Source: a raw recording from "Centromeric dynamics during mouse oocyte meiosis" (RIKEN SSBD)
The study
The collection holds confocal time-lapses of mouse oocytes in meiosis, made to follow SUMO, PIAS ligases, Sgo2 and PP2A at centromeres, and centromeric cohesion.

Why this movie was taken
It is one of several recordings of tagged SUMO1, SUMO2 or SUMO3, not chosen for what it shows, and may be uneventful. This oocyte expresses tagged SUMO2 in its conjugatable (gg) form, going by the folder name; "NG" in the file name may mean a NeonGreen tag, which is not confirmed. Left panel: fluorescence, a maximum projection of 10 planes 2.7 µm apart; green is tagged SUMO2, magenta is probably H2B-mCherry (chromosomes), not named for this set. Right panel: transmitted light, middle plane only. Field 30 µm, 0.085 µm per pixel. 59 frames about 10 min apart, 0 to 581.2 min; 29 are missing and black. No treatment is stated, and the stage at the first frame is not recorded. Projection hides depth. Whole-field jumps are probably microscope re-centring. Images are smoothed, gamma 0.8, with fixed contrast per channel; a weak channel may show mostly background. Bleaching is uncorrected.

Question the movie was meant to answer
Where is tagged SUMO2 relative to the chromosomes, and do its location and brightness change over the recording?

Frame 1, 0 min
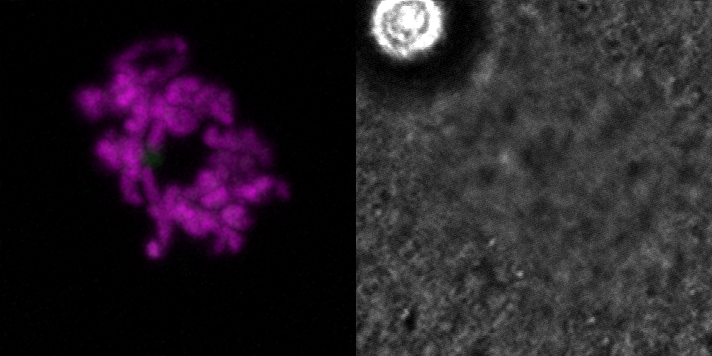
This is a mouse oocyte in meiosis, which in meiosis I carries 20 bivalents: paired homologues linked by crossovers and by cohesin along their arms. After the nuclear envelope breaks down, a spindle without centrosomes gathers and aligns them. Separase then cuts arm cohesin so homologues part, while Sgo2 and PP2A protect centromeric cohesin until meiosis II. SUMO2 is a small modifier whose exposed C-terminal diglycine lets E1 and E2 enzymes, helped by ligases such as PIAS, attach it to lysines; proteases remove it. The tagged, conjugatable form tests where SUMO2 accumulates as chromosomes align and separate, though signal alone cannot distinguish conjugated from free SUMO2.

The oocyte is probably in early prometaphase I. Its chromosomes, presumably marked by H2B-mCherry, are condensed into thick rods and loops, spread over about 18 µm around an empty centre rather than lined up on a plate. Transmitted light shows no nuclear outline or nucleolus, only smoother cytoplasm around them, where a spindle may be forming; the bright sphere is probably an oil droplet from injection. Tagged SUMO2 weakly coats much of the chromatin, strongest in two stretches on opposite sides of the ring, while the cytoplasm is almost dark. A brighter focus, 1–2 µm wide, sits at the ring's inner edge and may be a nuclear-body remnant. In other mouse oocytes SUMO-2/3 is nuclear before envelope breakdown and gathers on chromatin after it (PMC11496499), so this is probably SUMO2 left on or attached to chromatin. No centromere pattern can be assigned.

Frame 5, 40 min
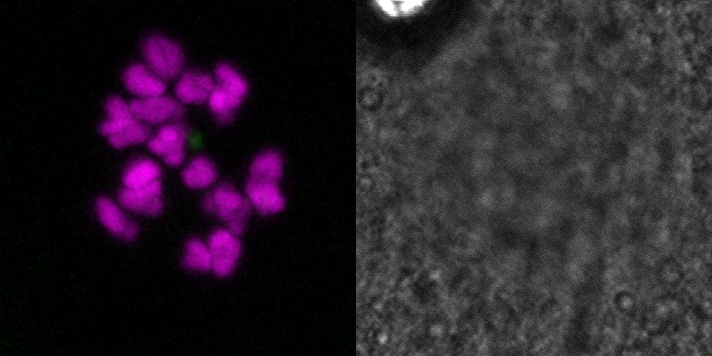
The oocyte is compacting and individualising its bivalents, which supports early prometaphase I. At 10 min the tangled loops had resolved into separate rods and an open ring, a shape expected when crossovers hold homologues together. By 40 min these have become short, thick, mostly distinct bodies about 2–4 µm across, with most of the shortening falling in the unrecorded gap. Condensins probably drive this; the brighter H2B signal fits the same chromatin packed into less volume, though overlap in the projection also contributes. The chromosomes still spread over about 20 µm without a plate, so the spindle has not yet aligned them.

As it compacts, the chromatin loses most of its tagged SUMO2. The coat was still clear at 10 min but by 40 min has fallen to about a fifth or quarter of its starting excess over the cytoplasm, while H2B brightened. SUMO proteases or release of unbound SUMO2 after envelope breakdown could do this. One bivalent on the flank keeps a faint patch. The bright focus brightened by 10 min and now lies in the space beside a bivalent, favouring a persisting nuclear-body remnant or aggregate over a centromere; in other mouse oocytes SUMO forms dots in the nucleolus (PMC9194678).

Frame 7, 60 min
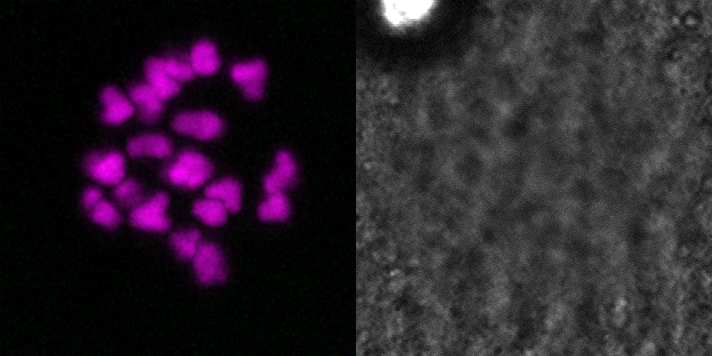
The oocyte is moving its bivalents apart from one another without yet aligning them, so it remains in prometaphase I. Between 40 and 50 min they shift relative to their neighbours while some still clump. By 60 min more stand alone, many as compact rods or wedges, and the group has widened by about 2 µm while keeping its length near 21 µm. Growing microtubules and chromosome-bound motors probably push and pull them outward. In other mouse oocytes, chromosomes spread over the surface of a microtubule ball before congressing, but the spindle is unlabelled here and rotation could also change the projected outline.

The single bright SUMO2 focus is gone by 50 min and has not returned at 60 min. A nuclear-body remnant may have dissolved as SUMO proteases acted or its scaffold came apart, though drifting out of the imaged depth is also possible. The faint patch on one flank bivalent remains at 50 min and is weaker at 60 min, while the other bivalents are close to background. Chromosomes thus appear to lose SUMO2 unevenly, one holding it longest; whether that patch marks a centromere cannot be told.

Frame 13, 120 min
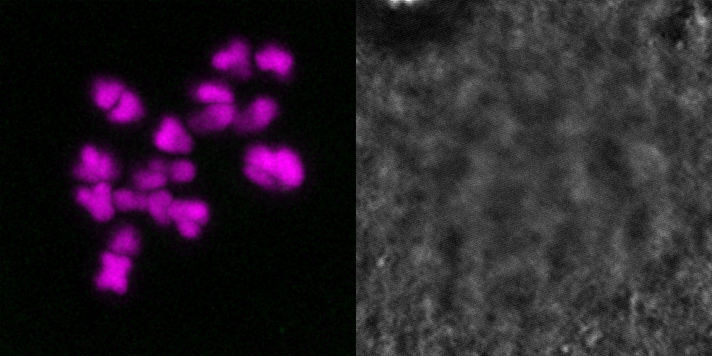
The oocyte is still in prometaphase I an hour later: it has rearranged its bivalents extensively but not gathered them onto a plate. They form looser clusters separated by wide gaps, still spread over roughly 20 µm, so the earlier widening has largely levelled off. Changing microtubule contacts and chromosome motors probably drive this shuffling; in other mouse oocytes, stable kinetochore attachments take hours to form. Without frames in between, individual bivalents cannot be traced or their speeds judged.

Several bivalents now show clearer lobes, including a cross-shaped one at the edge of the group, as expected if crossovers and arm cohesion still hold homologues together while spindle forces or further compaction reveal their arms. A nearby pair divided by a narrow cleft could be two homologues or touching neighbours, so it is not evidence of separation.

Tagged SUMO2 no longer follows the chromosomes as a whole, apart from a barely detectable spot at the edge of one flank bivalent that may be what remains of the earlier patch. The lost focus has not returned, so reorganisation brings no visible recruitment.

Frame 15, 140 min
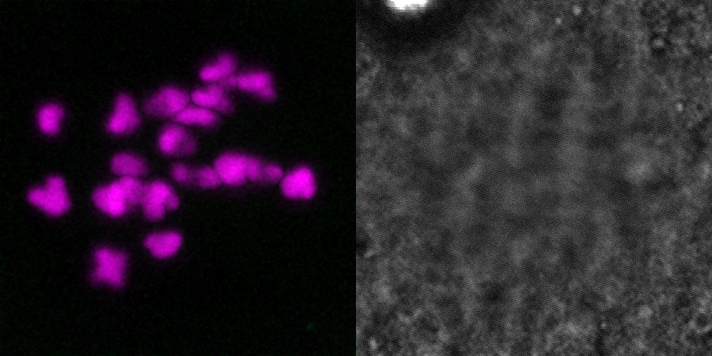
The oocyte keeps redistributing its bivalents without congressing them, so it remains in prometaphase I. The group has widened from about 19–20 to 24 µm while shortening slightly, and two bivalents now sit isolated on one flank. This revises the earlier view that spreading had levelled off. Growth or turning of a still-unstable spindle probably carries them outward, although rotation of the group could also change its projected width. Several bodies form a row near the middle, but the many others above and below show that it is not a metaphase plate. Within the row, two lobes joined by a dim bridge could be a bivalent under tension or overlapping neighbours.

The cross-shaped bivalent still appears at the edge, consistent with intact arm cohesion. The closely apposed pair can no longer be identified, so its fate is unknown.

Tagged SUMO2 remains undetected on chromosomes; a barely visible speck far from them may be a cytoplasmic aggregate or noise.

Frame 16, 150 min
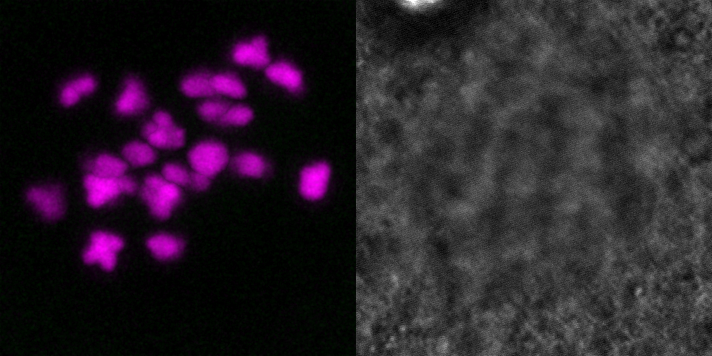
The oocyte is still shuffling its bivalents in prometaphase I, and the central row seen at 140 min has broken up: its outer members have drawn apart from the large central body, leaving clear gaps. That row was therefore a passing arrangement or chance overlap, not early congression. The group still spans about 25 by 20 µm. Weak, changing kinetochore attachments and motors on the chromosome arms probably drive these moves of a few micrometres in 10 min.

Two double-lobed bodies now lie side by side with nearly parallel long axes. They could be bivalents whose homologues are being pulled toward opposite poles, but overlapping neighbours would look the same. The cross-shaped bivalent shows its four arms more clearly, and roughly 18–20 bodies can be distinguished, close to the 20 bivalents expected if homologues remain joined. One flank bivalent has dimmed, probably by moving toward the edge of the imaged depth.

Tagged SUMO2 remains undetected on chromosomes, and the cytoplasmic speck has not persisted.

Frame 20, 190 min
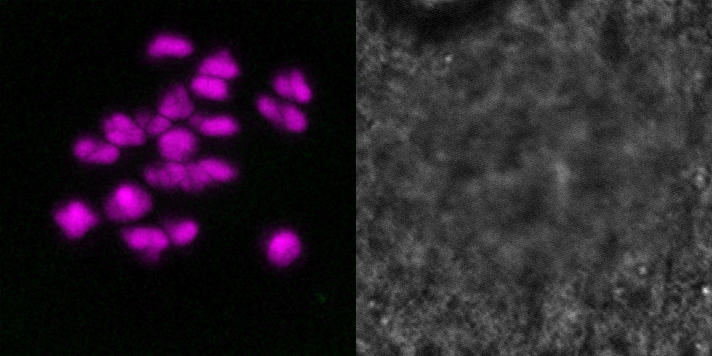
The oocyte remains in prometaphase I, but its bivalents have drawn closer together: the group has narrowed from about 25 to 22 µm, and several formerly outlying bodies now sit near neighbours. One stays isolated on a flank, and no plate has formed. Spindle forces may be starting to gather the bivalents, though rotation could also reduce the projected width, and the missing frames prevent tracing individual bodies.

Several elongated bodies, including double-lobed ones, now have roughly parallel long axes. Homologues being pulled toward opposite sides of a developing bipolar spindle could produce this, but the spindle is unlabelled and other bodies point differently. About 18 bodies can be counted, so the homologues still appear joined. The cross-shaped bivalent is no longer distinct; a diamond-shaped body at the edge may be the same one seen from another angle.

Tagged SUMO2 remains undetected on chromosomes. A faint speck several micrometres from the isolated bivalent could be a cytoplasmic aggregate or noise.

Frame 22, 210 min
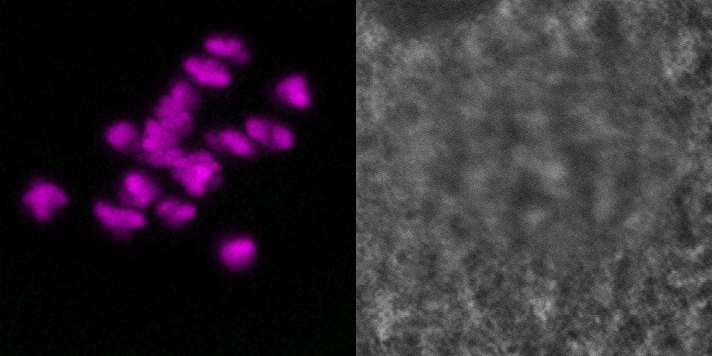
The oocyte is beginning to concentrate bivalents in the middle of its chromosome group, but it remains in prometaphase I. Several bodies that were separate at 190 min now crowd or overlap in an oblique band about 10 µm long, with two more bivalents near one end. Others remain well off the band, and the group is again about 24–25 µm wide, so the narrowing at 190 min was not sustained.

Several elongated bivalents flanking the band or near its end still have roughly parallel long axes, now tilted by perhaps 20° and lying across the band. Homologues under tension along a developing spindle axis that is turning could produce this. The band may therefore be early congression, but the earlier transient row, the unlabelled spindle and overlap in the projection call for caution. Merging of outlines also lowers the countable bodies without implying chromosome loss or fusion.

Tagged SUMO2 remains undetected on the chromosomes, including in the crowded band, and the distant speck is gone.

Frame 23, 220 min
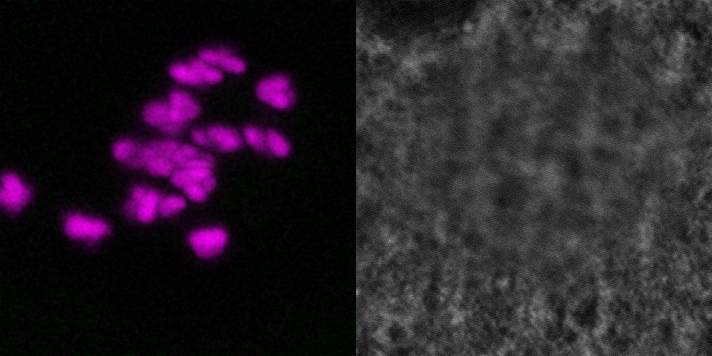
The oocyte is still crowding some bivalents at the centre of the group in prometaphase I, but it has rearranged the oblique band seen at 210 min. A two-lobed body, or overlapping pair, has parted from the band's upper end. The rest now form a cluster about 7–8 µm long in a different direction, reaching the small round body that stood apart before. The band was therefore not an established plate, which weakens its reading as early congression.

Bivalents move differently from one another: two on the lower flank shift outward by about 2.5–3 µm, while several near the middle barely move sideways. Unequal pulling through unstable kinetochore attachments, plus pushing on arms, could do this; rotation of the group may contribute. One outlier now reaches the field edge.

Two double-lobed bodies lie nearly end to end with clearer waists, possibly homologues under tension but still joined.

Tagged SUMO2 remains undetected on the chromosomes.

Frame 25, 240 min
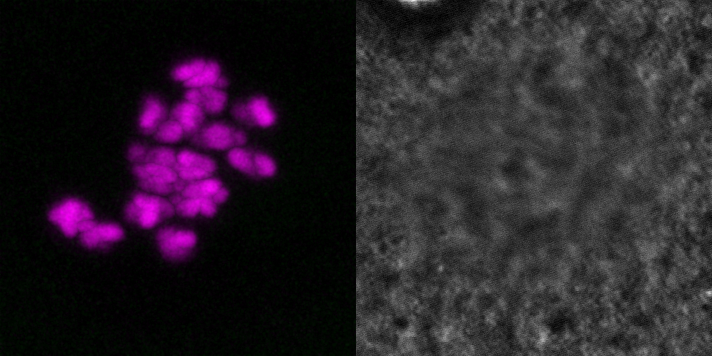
The oocyte is drawing its outlying bivalents back toward the group, but it remains in prometaphase I without a plate. The far outlier has moved inward by about 5 µm in 20 min and now touches its nearest neighbour, while two bivalents on the opposite flank have come in by about 2 µm. The group has narrowed from at least 25 to about 19 µm. Because bodies on opposite sides move inward by different amounts, stage drift cannot explain this; microtubule motors probably carry them back, although rotation could contribute. Narrowing at 190 min did not last, so this is not yet secure congression.

Within the group, the central cluster has loosened into bodies separated by dark clefts, so its earlier crowding was again temporary. One double-lobed bivalent keeps its shape with a sharp waist, consistent with homologues under tension but still joined; its former end-to-end partner no longer lines up with it.

Tagged SUMO2 remains undetected on the chromosomes.

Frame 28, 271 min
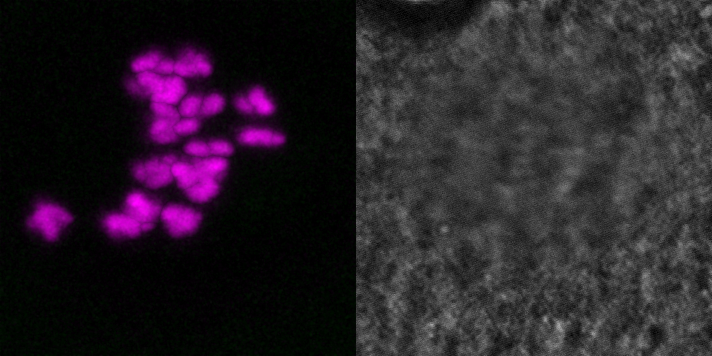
The oocyte is drawing most of its bivalents into a column about 16 µm long and roughly 8 µm across, but it is still in prometaphase I because at least three remain off it. At least four double-lobed or elongated bivalents now lie with their long axes almost parallel and across the column. One flank bivalent that was tilted at 240 min has turned into this direction. Homologues pulled toward opposite poles would line up this way, so a bipolar spindle axis is probably becoming established, with the column as a loose early plate. Earlier bands proved temporary, so this needs to persist.

The far outlier stayed near its partner at 251 min, then the two parted: it moved outward while the partner joined the group, widening their separation from about 3 to 6 µm. Its return at 240 min was therefore not lasting congression; it probably lacks stable bipolar attachment.

Tagged SUMO2 remains undetected on chromosomes despite this ordering.

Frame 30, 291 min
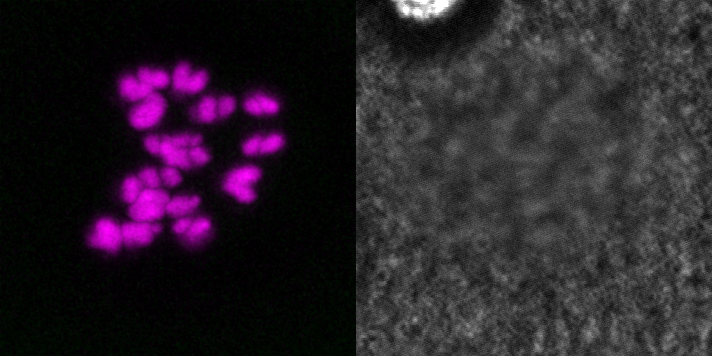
The oocyte is keeping its bivalents turned in one direction without tightening them into a plate, so it remains in prometaphase I. Several double-lobed bivalents, both within the column and on its flank, still lie with their long axes nearly parallel and across it. That order has lasted 20 min, strengthening the case for a bipolar spindle axis, although the spindle is unlabelled.

Positioning lags behind orientation. The far outlier has probably come in by about 4–5 µm to touch the end of the column, narrowing the group from about 22 to 17 µm. A notched bivalent now stands alone on the opposite flank, where two bivalents have barely moved, so stage drift cannot explain the rearrangement. It probably left the lower cluster, but the missing frame prevents tracing it. The column has also opened gaps along its length. Kinetochores probably still gain and lose balanced attachments. Paired lobes remain together, with no sign of homologue separation.

Tagged SUMO2 remains undetected on chromosomes.

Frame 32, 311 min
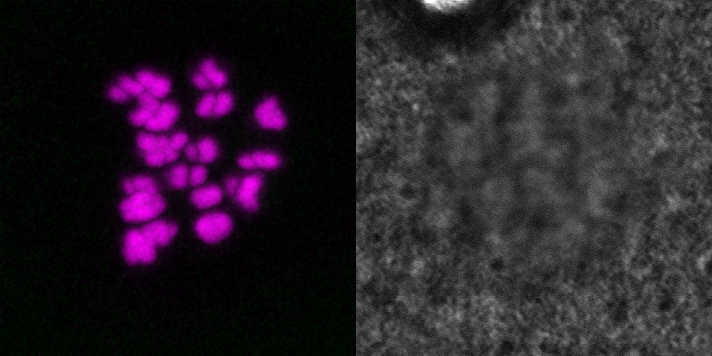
The oocyte is holding its common bivalent orientation while still shuffling positions, so it remains in prometaphase I. At least four double-lobed or elongated bivalents in the middle and on the flank lie roughly parallel, extending this order to about 40 min and supporting an established spindle axis. The alignment is incomplete: the uppermost flank bivalent has changed from two-lobed to triangular, and a two-lobed body at the lower end now looks round, probably because each turned relative to the view.

The former outlier has probably moved inward by about 3 µm, trimming the group's width to about 15 µm. The column, however, has opened into two loose files with a third flank group. Kinetochores are probably still exchanging attachments. These files are not separating homologue sets, because paired lobes remain together within each. One central bivalent, or two neighbours, shows a sharp dark cleft, perhaps tension across joined homologues.

Tagged SUMO2 remains undetected on chromosomes.

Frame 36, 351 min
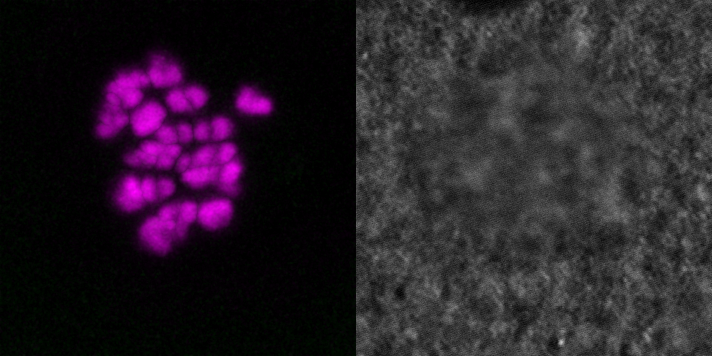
The oocyte is packing its bivalents more closely while keeping their common orientation, an advance within prometaphase I. The two loose files and most of the flank group have closed into one mass about 12–13 µm wide and 17 µm long, against a 15 µm total spread at 311 min. The two lower flank bivalents have probably moved in by a few micrometres to join its edge, though the missing frames prevent tracing them. One bivalent, probably the former triangular one, remains about 2.5 µm off the group and now shows two lobes, as if it had turned.

Near the middle, two double-lobed bivalents lie end to end with sharp, parallel clefts, and others above and below share roughly that direction. This extends the order to about 80 min, which favours a stable bipolar spindle axis with more kinetochores probably gaining balanced attachments. The mass is still too broad for a metaphase plate, and paired lobes remain together, so homologues have not visibly separated.

Tagged SUMO2 may be starting to return: a trace, close to the limit of detection, now follows the brighter chromatin, with a few weak spots on different bivalents.

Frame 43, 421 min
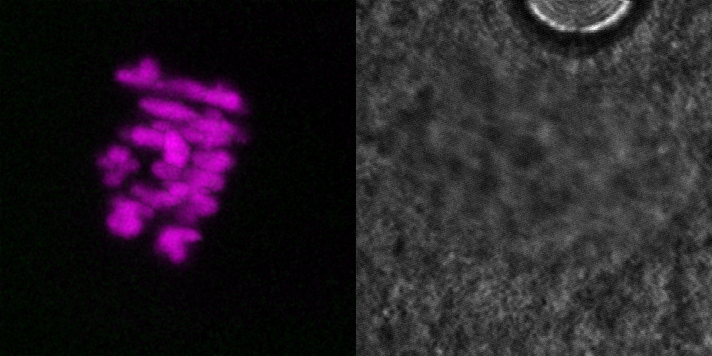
The oocyte is now stretching its chromosomes along one shared axis, probably as pulling on the homologues strengthens; this could be late prometaphase or the start of anaphase I. In other mouse oocytes, spindle elongation stretches bivalents as prometaphase gives way to metaphase (PMC12457643). At 381 min the mass had loosened to about 14 µm wide: the detached bivalent had probably rejoined, while a round body stood out on the opposite side. The compact, double-lobed bodies then remained. By 421 min many have become smooth rods up to about 5 µm long, and end-to-end bodies make a streak of roughly 10 µm. The shared axis has turned by about 30° since 381 min.

One side now forms a fairly continuous file, whereas the other stays ragged, with material bridging them. Separase may have begun cutting arm cohesin, but bivalents under tension would look similar, and no clear gap divides two sets. The group is still 12–13 by 17–18 µm, so this is at best a ragged plate.

Tagged SUMO2 is returning to the chromosomes: it was faint at 381 min and nearly doubles its excess over the cytoplasm by 421 min, spread along arms with small brighter spots, while H2B is unchanged. Renewed attachment before segregation would explain this.

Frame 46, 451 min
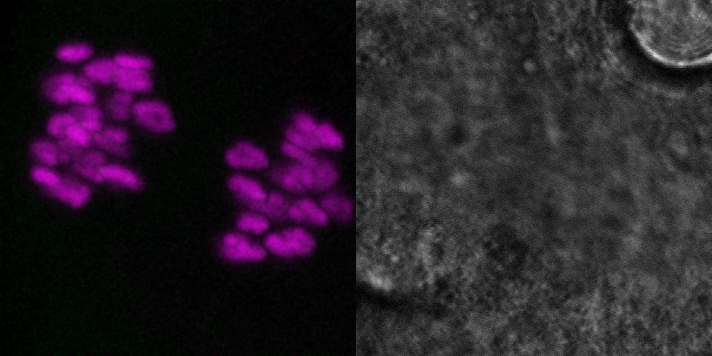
The oocyte has gone through anaphase I. By 431 min it had packed its bivalents into a band about 10 µm wide and 15 µm long, with parallel, stretched bodies and fine clefts near the middle. Bivalents pulled toward both poles are long, so this width fits a metaphase I plate, and 421 min was more likely late prometaphase than anaphase onset. By 451 min two chromosome sets lie about 17 µm apart along the axis the rods had shared. The two halves of the band were already centred about 4 µm apart, so each set averaged at least 0.3 µm/min, probably through spindle elongation and kinetochore pulling.

Separase has presumably cut arm cohesin, releasing the crossovers. Sister chromatids should stay paired through centromeric cohesion protected by Sgo2–PP2A, but individual sisters are unresolved. About 14–16 bodies are countable per set; overlap and the field edge could hide the remainder of the expected 20. A few chromosomes trail on the inner sides, but none is stranded between the sets.

Tagged SUMO2 stays weakly on the chromosomes. It reaches its meiosis I high at 431 min since the early coat faded, then dims at 451 min, when faint spots remain on some separated chromosomes. None appears between the sets, matching fixed oocytes with SUMO-2/3 on anaphase chromosomes but not the midzone (PMC11496499).

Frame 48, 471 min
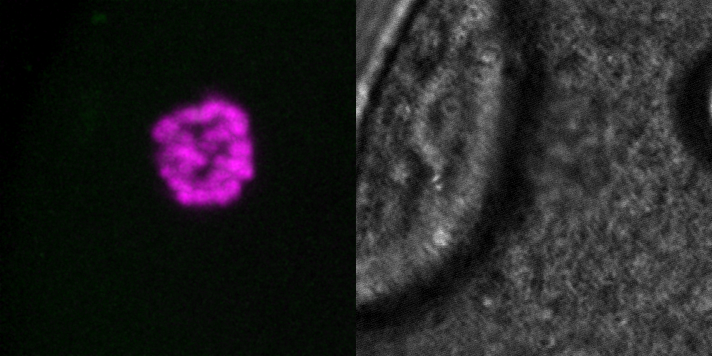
The oocyte appears to be completing the first meiotic division, packing chromosomes into one compact ring about 8.5–9 µm across; each set spanned roughly 12 by 14 µm at 451 min. Individual bodies have merged into a bright, almost continuous rim with a few inside, suggesting a telophase I set clustering around spindle microtubules, viewed nearly end-on. The field has shifted and a frame is missing, so which set this is cannot be traced.

The compact set has gained tagged SUMO2 strongly. Its excess over the cytoplasm is about five times that at 451 min, far more than the rise in H2B, so crowding alone cannot explain it. The signal coats the whole ring, with one brighter spot about 1 µm wide. In somatic cells SUMO-2 transiently modifies RepoMan on telophase chromosomes (PMC8445599); a similar burst of attachment at division exit is plausible here. Diffuse SUMO2 in the cytoplasm has also nearly doubled.

Transmitted light now shows a rounded compartment beside the chromosomes, bounded by a dark furrow-like edge: probably the first polar body, cut off by an actomyosin ring. Its chromosomes are not visible, so extrusion is likely but unproven. A small SUMO2 speck and a very faint patch appear over it.

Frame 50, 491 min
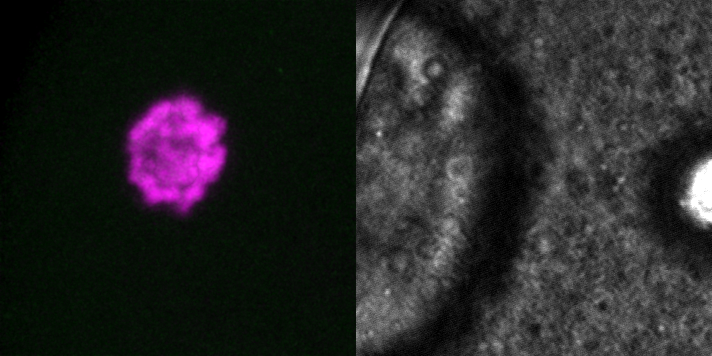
The oocyte still holds its visible chromosome set in one compact group after anaphase I, now filled across the middle instead of open. The dark gaps inside the ring at 471 min have largely closed with softer H2B signal, while the outline stays about 8.5 by 10 µm, so the set has hardly tightened further. Chromosomes may have moved inward or tilted as the telophase spindle reorganises, but the second set lying above or below would also fill the projection. The knobby rim suggests that the chromosomes remain condensed, as expected because mouse oocytes enter meiosis II without a full interphase.

Tagged SUMO2 on this set has grown by about another half since 471 min, against about a tenth for H2B, and covers almost the whole mass. Attachment to chromatin therefore probably continues through telophase, although tagged protein is also becoming more plentiful in the cytoplasm.

The group has shifted by about 2.5 µm and now straddles the dark furrow-like boundary of the presumed polar body, which still bulges beside it. With depth hidden, it cannot be assigned to the oocyte or the polar body, and extrusion remains unproven. The faint SUMO2 signals over the presumed polar body are gone.

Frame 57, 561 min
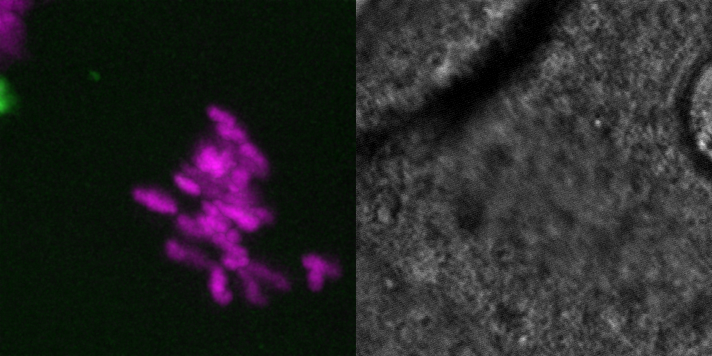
The oocyte has entered meiosis II and is probably in prometaphase, loosening its compact chromosome set to build a second spindle. The set stays ring-like through 511 min and widens to a knobbly oval at 531 min; by 551 min it has opened into separate rods, many roughly parallel, spread over about 13 by 18 µm. These are probably sister pairs still joined by Sgo2–PP2A-protected centromeric cohesion. By 561 min their order has loosened and one Y-shaped body lies apart, so attachments are probably unstable and no plate has formed.

Tagged SUMO2 leaves the chromosomes as they loosen, and unevenly. It still coats the set at 511 min, but by 531 min it has halved and stands out as several foci about 1 µm wide; a handful remain at 551 min and two or three at 561 min. Arms thus seem to lose SUMO2 before discrete sites. These could be centromeric regions, but no centromere marker tests this.

A second H2B mass beyond the dark boundary at 561 min strongly supports polar body extrusion. A SUMO2 patch inside that compartment, very faint at 501 min, is clear at 511 min and saturated at 531 min, when it also shows weakly in the H2B channel. It may be a midbody remnant, an aggregate or autofluorescence; movement in depth could add to its brightening.

